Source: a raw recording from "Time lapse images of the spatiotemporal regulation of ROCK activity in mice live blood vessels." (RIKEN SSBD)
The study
Subcutaneous arterioles of living mice were imaged by two-photon microscopy before and after focal laser ablation, used as a model of vasospasm. Mice carried FRET sensors for ROCK, ERK or PKA, or a smooth-muscle calcium sensor; some received drugs or PBS.

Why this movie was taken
It is one of several untreated control recordings with the ROCK sensor, for comparison with drug-treated mice. Top: total sensor fluorescence (grey; structure, not activity). Bottom: FRET/CFP ratio relative to its baseline median, blue 0.8 through green 1.05 to red 1.3 (higher = more ROCK activity), dim where signal is weak, grey where a detector saturated. Channel identities are inferred. The sensor is not specific to smooth muscle; the ratio is uncalibrated and unreliable in burned tissue and flowing blood. Oblique streaks in the lumen are probably moving blood cells. One optical plane, 145 x 36 µm, 37 frames 5.01 s apart (0 to 180 s). Frames 1-10 are baseline; 11-12 are black, with ablation inferred in this pause; imaging resumes at frame 13 (60 s). Presumed target: 55% across, 74% down. Spatially smoothed; no motion or focus correction, so focus or stage shifts can alter the view and ratio.

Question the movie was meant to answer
Do the vessel's shape and the ROCK sensor ratio differ before and after focal ablation, and if so where and when?

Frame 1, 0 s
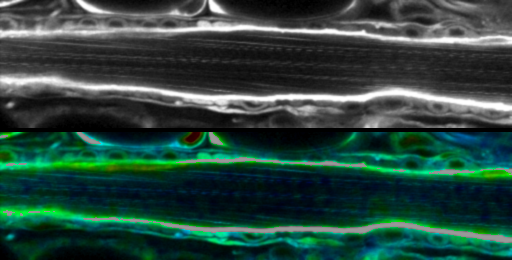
This arteriole sets its resistance through smooth-muscle cells wrapped around an endothelial tube. Calcium drives myosin phosphorylation and contraction, while RhoA-activated ROCK inhibits myosin phosphatase, so tone is held at a given calcium level. The experiment will injure one spot, presumably on the lower wall just past midlength, and ask whether the vessel constricts and whether ROCK activity changes there or along the wall.

For now the vessel is open and perfused: the lumen is roughly 14–19 µm wide, and its dashed oblique streaks are probably blood cells moving during the scan. The very bright continuous line bordering it is probably endothelium, perhaps with light from the elastic lamina. Outside it, rounded profiles with dark centres fit circumferential smooth-muscle cells cut across, their nuclei probably excluding the sensor. Thin, elongated cells or processes lie farther out, and the large dark bodies above, with thin bright rims, are probably adipocytes.

The outer, smooth-muscle-like cells sit a few percent below the sensor's baseline median, with no focal ROCK hot spot at the presumed target. One patch along the luminal side of the upper wall, left of midlength, already has a raised ratio of about 1.09, though it borders the saturated lining. Because much of the inner wall saturates the detector, ROCK activity must be judged mainly in the outer cells. The lower wall's gentle bulge into the lumen predates injury and should not later be mistaken for spasm.

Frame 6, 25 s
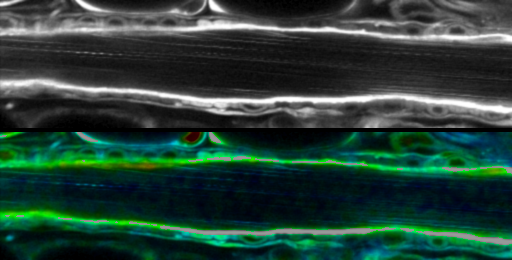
The arteriole relaxes before any injury. The lower wall moves outward by roughly 1 µm along much of its length, and its bulge past midlength flattens gradually, widening the lumen there from about 15.5 to 17 µm. The upper wall moves the other way by less, about 0.3–0.6 µm along most of its length. Because the walls separate, simple stage drift is unlikely. Spontaneous tone fluctuation (vasomotion) or a small pressure change could explain it, as smooth muscle yields and the wall thins, but a small focus shift could also contribute. Changing streaks in the lumen suggest that blood keeps flowing.

ROCK activity shows no clear matching trend: the smooth-muscle-like outer cells stay near or below baseline, rising by no more than about 2%, which focus alone could produce. The lower inner wall stays too saturated to rule out a ratio change there.

The raised-ratio patch on the upper inner wall persists nearly unchanged. Neither it nor this slow diameter change should later be credited to ablation.

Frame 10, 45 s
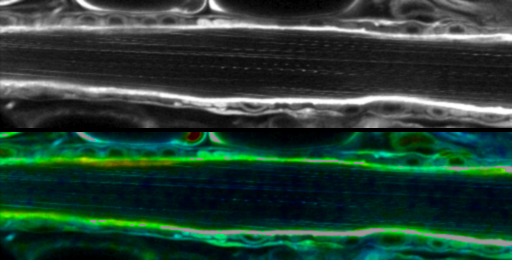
The arteriole remains uninjured and keeps relaxing. Since 25 s the lumen has opened by a further 0.3–1.2 µm on both sides of midlength, most at the far left, where the upper inner wall moves outward by about 1 µm and the lower wall's shallow crest flattens. Over the whole 45 s the vessel has gained roughly 1.5–3 µm, or about 10–20% of its width. Past midlength, the lower wall and the round cells beneath it shift outward together by only about 0.5 µm in this interval. Because the two walls move apart, pure sideways drift cannot explain this. Falling tone or higher pressure probably can, though a focus shift could also mimic it, especially where the inner wall looks diffuse.

ROCK activity shows no sustained change in the readable outer cells, which drift by no more than a few percent. The raised-ratio patch on the upper inner wall strengthens slightly, by about 3%, with no counterpart in the muscle outside it. Streaks still fill the lumen, so blood is probably still flowing. This is the last baseline view: the vessel has been drifting wider, so later narrowing would reverse that trend.

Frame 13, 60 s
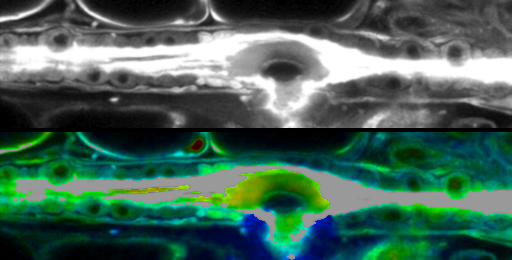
Injury has driven the arteriole into intense spasm within the 15 s gap. On both sides of the wound the walls have closed in from about 17–21 µm to a bright core of roughly 5–8 µm. Smooth-muscle cells stand taller and rounder and press a scalloped edge into the core, as expected when contracting circumferential cells shorten and thicken. Calcium entry or release probably triggered this; pressure lost through the wound could help the tube collapse. The core is probably crowded, folded endothelium and trapped luminal contents. Flow streaks are no longer visible, though saturation prevents a firm call on flow.

At the wound, the lower wall is breached and bright material extends outward. This segment stays wider, probably because burned muscle cannot contract or debris or clot props it open.

Readable muscle away from the burn shows no ROCK rise yet: its ratio is within a few percent of the last baseline view, slightly lower along the left upper row, although the constriction is already near its tightest. The high-ratio dome and low-ratio surroundings at the breach are not reliable ROCK signals.

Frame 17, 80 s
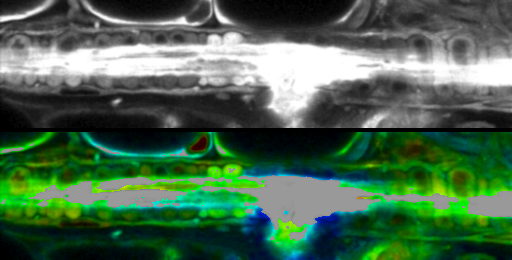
ROCK activity now appears to climb in smooth muscle already in spasm. From about 65 s the ratio rises stepwise in the rounded cells of both walls, on both sides of the wound, from near baseline to clearly above it by 80 s. This lag suggests that calcium started the contraction, and that ROCK, by inhibiting myosin phosphatase, may now help hold it. Some surrounding tissue rises too, so part may be non-muscle signalling or an optical shift.

The vessel remains tight. Left of the wound the core looks slightly wider, but many muscle profiles change at 75–80 s, so a focus shift could explain this without relaxation.

At the wound, the dark-centred dome vanishes by 65 s and the upper wall sinks by 2–3 µm. A collapsing gas bubble probably explains this better than my earlier debris prop, though detector overload may have shaped the dome. Two muscle cells bordering the burn become brighter and rounder, probably contracting or injured; the adjacent low ratio remains unreliable.

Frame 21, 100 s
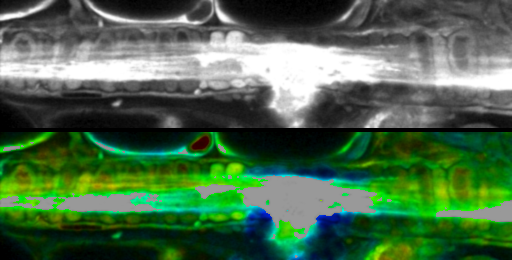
The arteriole stays in spasm while its wall shifts relative to the imaging plane. Mainly at 80–85 s, the lower wall left of the wound moves outward by about 1 µm; the fat cells hardly move. Along the upper wall, smooth-muscle profiles lengthen into bands running across the vessel, most clearly right of the wound. This oblique view supports a circumferential wrap. The contracting tube has probably twisted or shifted in depth, so the thinner bright core left of the wound is not clear evidence of further constriction. It also strengthens the suspicion that the core's earlier widening was optical.

ROCK activity probably remains raised, consistent with sustained inhibition of myosin phosphatase. The newly readable upper band has a high ratio, but lacks a baseline view of the same cells; the lower-wall cells show no sustained further rise. A brief peak in one band at 95 s is not sustained.

The breach barely changes. The bright upper-wall muscle cells beside it now look taller, through contraction, injury or the altered plane.

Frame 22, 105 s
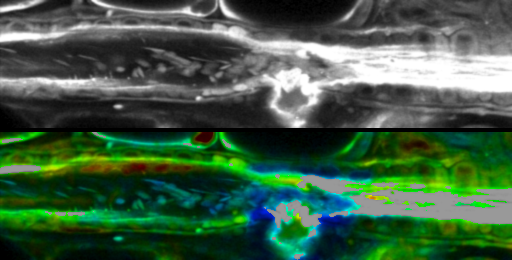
The arteriole left of the wound abruptly reopens. Within 5 s its bright core gives way to a dark lumen roughly 14–18 µm wide, while the segment right of the wound stays collapsed. The upper wall moves outward most and pushes the nearby fat-cell borders with it, while tall smooth-muscle profiles flatten, including the bright cells beside the burn. Returning blood pressure probably forced this segment open as its muscle yielded; a focus shift alone would not produce such one-sided dilation. The core's return to thin wall linings supports the idea of folded endothelium.

Blood cells fill the reopened lumen as streaks farther away and compact profiles near the wound. They are probably slowing against the closed segment, which suggests that blood enters from the left. The breach now resolves into a bright-rimmed, dark-centred crater.

ROCK activity does not visibly switch off with this dilation: the reopened muscle's ratio falls by only about 2% from 100 s. In matched wall layers it is still about 8–10% above the last baseline view on the upper wall, and somewhat less on the lower. Stretching and changed optical overlap could hide a small fall. The high-ratio strip inside the upper lining lies where a raised-ratio patch existed before injury and is now stronger, about 1.19 against 1.12, but it is not clearly in muscle and is weak evidence of ROCK activation.

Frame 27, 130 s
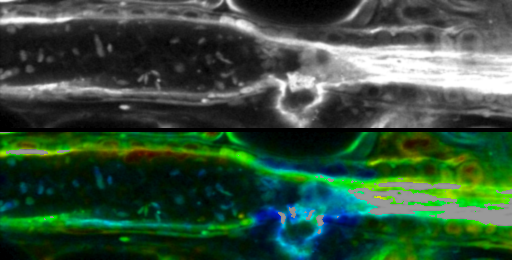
The arteriole left of the wound refills beyond its pre-injury width, to about 19–22 µm, roughly 2–3 µm wider than at 45 s along most of this segment, while the right segment stays in spasm. Most widening is over by 115 s but it creeps on, and the upper fat cells are pushed farther outward. Full pressure against a blocked outlet probably distends this segment, although a different imaging depth could add to the apparent width.

Blood stalls there: the long streaks of 105 s become compact discs and rods by 110 s. One V-shaped cluster stays beside the lower wall, probably adherent, while others still shift. At about 3 µm, many are probably platelets among unlabelled red cells, refining the earlier "blood cells".

Between 110 and 115 s, loose clumps between wound and closed segment give way to a smooth wedge that persists. A platelet plug is likely, though leaked sensor from lysed cells is possible; its low ratio is unreliable.

The ROCK ratio stays raised even in the dilated segment: upper-wall muscle holds about 7–10% above the last baseline view, and only part of the lower wall eases. Muscle right of the wound is similarly raised, by about 8–11%. Since one segment is wide open and the other shut at similar ratios, the ratio alone does not set diameter here.

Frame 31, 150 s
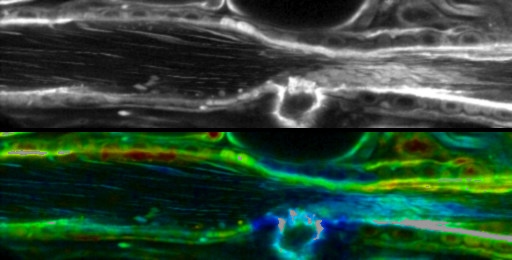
The arteriole right of the wound reopens, and blood flows through the whole field again. At 140 s this segment is still shut. By 145 s the stalled cells have stretched into slanted profiles and the wedge's tip pushes into the core. By 150 s the core has parted into two thin linings around a lumen roughly 11–13 µm wide. Away from the wound, the lower wall and its muscle cells move outward by about 3 µm, of which nearly 1 µm is a drop of the whole tissue. Pressure behind the block probably pried the spasm open. The readable muscle shows no clear ROCK fall beforehand, so loss of ROCK activity need not be the trigger.

Long streaks converge through the throat beside the burn, still only about 8–9 µm wide. A clump holds at the former V-shaped cluster's site despite the flow, supporting adhesion.

The wedge was less solid than my platelet-plug reading implied: it shears into a streaky, tapering plume, probably loose platelets or leaked sensor swept downstream, supporting flow from the left.

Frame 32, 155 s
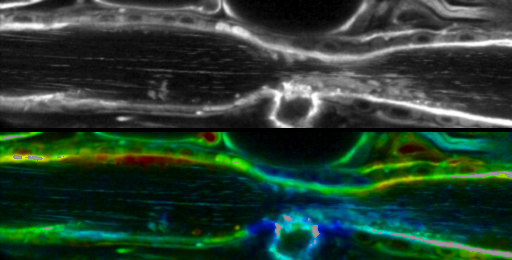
The arteriole right of the wound opens fully, 5–10 s after its core first parted. Toward the far right the lumen grows from about 11–13 to 20–22 µm, matching the left segment, and the paired linings of the upper wall merge into one taut line, probably folded endothelium pulled smooth as pressure stretches the tube. The whole tissue also drops by about 1 µm, so the lower wall's shift is only partly dilation, but the upper wall moves outward against it. The throat beside the burn stays near 9 µm, probably because damaged wall there cannot stretch.

Fast flow scours the plume: it shrinks to blobs and small bright dots along the lower wall just downstream, probably platelets lingering in sheltered, slow flow. The upstream clump splits and sits about 3 µm farther downstream, so its adhesion looks weaker than I suggested.

ROCK activity does not fall measurably in the reopened muscle: its ratio is the same within about 1–2% before and after the segment springs open, and remains raised over baseline. The muscle is therefore stretched open with its ROCK signal still up, rather than released by losing it.

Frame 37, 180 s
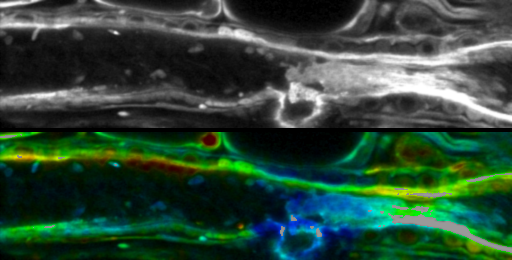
A probable platelet plug now stops the arteriole's flow, and the segment right of the wound then goes into spasm again. From 155 to 160 s the plume thickens beside the breach while long streaks still show fast flow. By 165 s packed, rod-like cells span the lumen just downstream, and upstream streaks shorten into discs and rods, so blood is nearly stalled. By 175 s the plug's core is nearly uniform and its downstream margin looser. My "scoured" plume was therefore only a brief thinning; the upstream clump disappears by 165 s, confirming weak adhesion.

Between 175 and 180 s both right-hand walls move inward, narrowing the lumen from about 16 to 8–10 µm, as muscle profiles stand taller. Platelet thromboxane or serotonin could drive this; pressure lost beyond the plug may help. The left segment also narrows, by under 1 µm at its far end but by roughly 3 µm nearer the wound, where both walls move inward, so the response is not confined to one side of the plug.

Readable muscle shows no ROCK rise beforehand: on the right its ratio is flat from 155 to 175 s, still raised over baseline. The brighter, higher-ratio lining at 180 s coincides with movement and saturation, so whether ROCK sustains this second spasm remains open.

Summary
The arteriole balances blood pressure against tone in circumferential smooth muscle. Calcium drives myosin phosphorylation, while ROCK sustains it by inhibiting myosin phosphatase. During baseline (0–45 s), the perfused vessel relaxed by about 1.5–3 µm. By 60 s, after injury, its 17–21 µm lumen had collapsed to a 5–8 µm core on both sides of the wound, with muscle cells rounded and thickened. The ROCK ratio in readable muscle rose mainly from 65 to 80 s, and the spasm held to 100 s. The left segment, probably upstream, reopened at 105 s, trapped blood cells and dilated 2–3 µm beyond its pre-injury width. Its muscle ratio stayed raised, easing only in part of the lower wall. The right segment reopened at 145–155 s, again without a ratio fall, and fast flow returned, while the burned throat stayed near 9 µm. Pressure probably forced both openings. From 155 to 165 s, a probable platelet plug formed beside the breach and nearly stalled flow. Between 175 and 180 s, the right segment narrowed again to 8–10 µm, and the left segment narrowed by up to about 3 µm near the wound.

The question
Partly answered. Shape clearly differs: the 0 and 60 s frames show spasm extending well beyond the wound, 105–110 and 150–155 s show stepwise reopening, and 180 s shows a second narrowing, strongest downstream. The ROCK ratio differs too: readable muscle shows no rise at 60 s, a clear one by 80 s and about 8–12% by 100 s. It then stays raised after reopening in upper-left and right muscle, returning only partly in the lower-left wall. The rise follows the constriction, so it cannot be shown to start it, and it outlasts the first spasm, so a raised ratio alone does not keep the vessel shut. Saturation, a shifting plane, nearly equal rises in some surrounding tissue and the missing 45–60 s interval prevent a causal conclusion. The overall ratio also rose after ablation in a fasudil-treated recording of this dataset (dose unknown), so some of the rise may not be ROCK. Burn-site ratios are unreliable, and there is no sham.

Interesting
1. The two segments reopened about 40 s apart, neither with a clear ROCK fall, and the left one dilated past its baseline width while its ratio was still raised. Pressure may overcome muscle in sequence. Confidence is high for the order, moderate for the cause. Measure or clamp upstream pressure while imaging muscle calcium and ROCK.

2. The lumen material first sheared away when flow returned, then packed into a flow-stopping plug; the right segment narrowed 10–15 s later. Platelet thromboxane or serotonin, or lost downstream pressure, could cause this; narrowing on the upstream side too makes pressure loss beyond the plug an incomplete explanation. Confidence is moderate for platelets, low for the link. Label platelets, deplete them or block these mediators, and compare with mechanical occlusion.

3. During spasm, the bright core replaced the open lumen, then separated into linings that pulled taut on reopening. Folded endothelium may help close the lumen and reopen without tearing. Confidence is moderate for folding, low for intactness. Use an endothelial membrane reporter, fast volumes and a plasma dye to test folding and leakage.

